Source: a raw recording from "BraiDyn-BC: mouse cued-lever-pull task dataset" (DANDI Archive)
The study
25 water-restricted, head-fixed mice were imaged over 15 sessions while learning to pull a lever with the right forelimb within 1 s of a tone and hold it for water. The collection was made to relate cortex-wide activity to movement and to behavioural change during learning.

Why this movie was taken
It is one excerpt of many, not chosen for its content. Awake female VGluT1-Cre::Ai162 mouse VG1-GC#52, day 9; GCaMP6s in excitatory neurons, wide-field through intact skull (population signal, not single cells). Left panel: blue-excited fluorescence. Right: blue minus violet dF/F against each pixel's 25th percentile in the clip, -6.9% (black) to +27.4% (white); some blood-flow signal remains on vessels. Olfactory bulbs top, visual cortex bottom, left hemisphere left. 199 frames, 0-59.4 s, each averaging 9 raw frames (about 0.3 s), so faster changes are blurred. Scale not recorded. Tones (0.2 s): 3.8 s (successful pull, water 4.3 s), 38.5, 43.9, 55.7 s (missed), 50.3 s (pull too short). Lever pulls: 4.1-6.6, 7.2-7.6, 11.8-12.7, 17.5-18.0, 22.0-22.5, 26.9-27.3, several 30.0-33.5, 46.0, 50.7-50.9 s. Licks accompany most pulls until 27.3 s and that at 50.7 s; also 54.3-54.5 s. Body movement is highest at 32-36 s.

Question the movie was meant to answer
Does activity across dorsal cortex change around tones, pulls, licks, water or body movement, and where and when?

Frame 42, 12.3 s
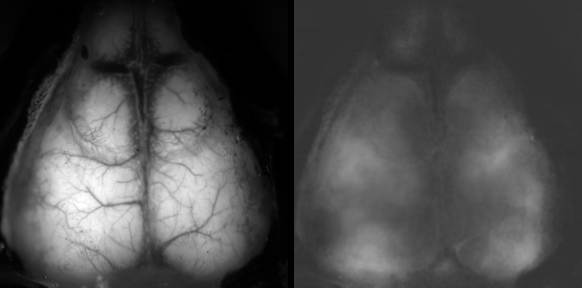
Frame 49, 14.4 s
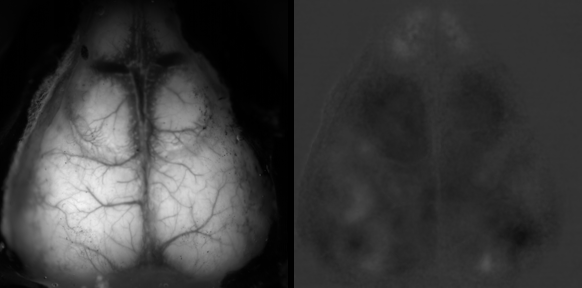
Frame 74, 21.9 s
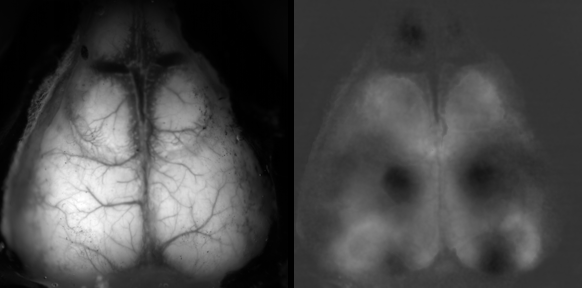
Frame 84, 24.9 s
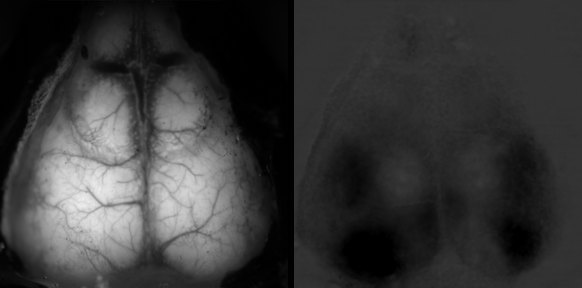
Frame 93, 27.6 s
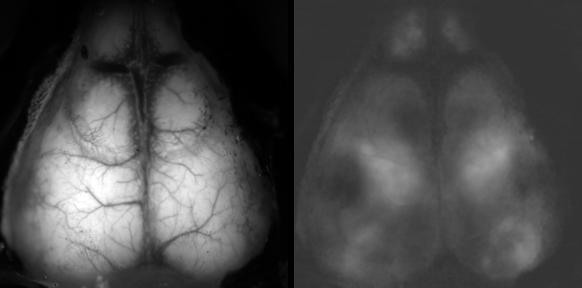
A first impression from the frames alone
Discrete paired limb patches fall below baseline while midline, frontal or visual cortex is active, then become among the strongest sites. Seen: compact, rounded, mirror-image low patches at 15.0, 20.1 and 21.9 s, with a left one at 30.3 s, while retrosplenial, midline or frontal cortex is raised. The same places are strong at 23.1-23.7, 27.6 and 30.9 s. An earlier low occurs at 3.3 s, before the tone. Established: the sensor reports excitatory neurons, so a low means less excitatory calcium signal, not direct evidence of inhibition. Inference: limb cortex may be held down before action or during stillness, then released or driven by feedback. The 15.0 s case, with no pull following at once, suggests a competing network state rather than motor preparation alone.

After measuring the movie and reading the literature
Limb cortex dips before many lever pulls
In a mouse pulling a lever for water, two mirror-image spots, probably the hindlimb part of touch cortex, were dim just before 5 of 8 separate pulls and bright within about a second after, resembling a quieting before movement that others have reported; other mice showed it less surely.

What is not established comes first: no touch map names these patches, movement is known only as 2-s means, and the quiet-matched test is convincing in one mouse alone.

A mouse about to pull a lever often sits still first, and a pair of spots in its touch cortex dims. Two rounded, mirror-image places lie at the medial ends of the somatosensory bands, where hindlimb cortex is expected. At 15.0 s and 20.1-21.9 s they sit 3-6% below their 25th-percentile level while midline and visual cortex brighten; at 23.1 s they reach 13-14%. The sides move together (r=0.87).

The holes are visible in blue light and corrected contrast follows blue at 0.94-0.96. Subtracting violet deepens them, by roughly 40% at 21.6 s, and makes most of the low at 3.3 s. Averaging into 0.3-s frames and excerpting cannot create paired holes, but the clip's own percentile defines 'below baseline'.

The first reader saw the patch fall while other networks were active. The order differs: it is already low when midline bursts begin, and barely moves at 21.0-21.6 s as retrosplenial cortex climbs 9 units. Over 39 bursts away from pulls it rose by 2.2 on average and fell in 12; but leaving out the day-2 movie it fell in 8 of 16, including 4 of 4 in one mouse. Suppression is thus unlikely as a rule, not excluded.

The patch follows the body: it rises with load-cell movement in 6 of 6 movies, 5 at p 0.03. It was low just before 22 of 40 pulls in four mice, about 8 expected, though the null reached 26. In the main movie, pre-pull levels (8 pulls, median -3.6) lie below quiet times without a coming pull (28 blocks, 3.2; p 0.002), also at low load (5 against 13, p 0.003). In the other mice p was 0.33, 0.19 and 0.013 with 4, 6 and 2 control blocks. Low episodes led to a pull in 22 of 26 across task movies, but those mice pull often, and in the same mouse on day 2 and at rest none of 14 did. Three of eight pulls here lacked the low, and some still periods sit near zero.

The source paper says somatosensory activity correlates with pulls; its Fig. 7 caption describes maps from -1 s, unseen by us. A self-initiated lever-pull study reports a negative phase before pulls, limb cortex most informative, and reduced movement (PMC9671502). This looks like that phenomenon, seen focally in single events. Whether depth signals readiness beyond stillness needs frame-rate movement and video over many sessions.

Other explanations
Preparatory or withholding state beyond stillness (about 0.3, overlaps the best explanation). For: load-matched difference in the main movie. Against: not established in other mice; 14 low episodes with no pull following on day 2 and at rest; lows at 15.0 and 43.5 s without a pull.
Active suppression by a competing midline/visual network (about 0.1). For: the patch fell in 12 of 39 retrosplenial rises away from pulls; without the day-2 movie in 8 of 16; 3 of 5 in the main movie and 4 of 4 in rec_16130747 (mean -2.2). On day 2 patch-minus-ring and retrosplenial correlate at -0.42. Against: mean patch change +2.2 over 39, +0.9 over 16; patch and retrosplenial correlate positively in 6 of 6 movies (0.36-0.85); lows start before bursts. Scattered light could mask a small dip. Not excluded.
Haemodynamic or correction artefact (about 0.05 as whole cause, real contributor to depth): subtraction supplies roughly 40% of contrast at 21.6 s, but the holes are in blue alone.
GCaMP6s decay after the previous pull: explains part of each fall (patch drops 6.4 in the 0.9 s before midline bursts), not a low lasting 20.1-21.9 s.
Motion, saturation, clipping: not vessel-shaped; left-panel saturation 2.6%/0%, zero clipping 1%.

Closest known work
Nearest: PMC9671502 (opened by keyword passages). Self-initiated, water-rewarded lever pulls under widefield calcium imaging: a negative ('inhibitory') phase from about 5 s before pulls, fewer body movements beforehand, somatosensory-limb cortex the most informative single area. Same: limb low before self-timed pulls with quieting. Left as new here: single-event, compact paired holes at probable hindlimb cortex, sometimes with midline cortex active, in a tone-cued task.
PMC10120783 (opened, passages): S1 nodes rise most over rest in steady walking. Same: movement dependence. Differs: locomotion.
PMC5883328 (opened, passages): limb sensorimotor voltage rises with running, barrel cortex falls. Differs: voltage sensor, running.
PMC12307678 (source, opened): same data, no statement of this.

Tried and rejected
Midline bursts as the general cause: rejected, as the patch rose on average (+2.2 in 39 bursts, 23 of them day 2; +0.9 in the other 16, where it fell in 8). Pure subtraction artefact: rejected from blue-only maps. Pre-pull low as an absolute fall in every mouse: not held; blue-only patch level is not low in rec_16130864 (p 0.52) and weak in rec_16130700 (p 0.06); the corrected level in rec_16130864 has p 0.07. Quiet-matched test: the first run failed on missing values, was rerun, and remains underpowered outside the main movie. Resting movie: two isolated pulls, p 0.32 and 0.28. At rest, patch-minus-ring against load p 0.07.

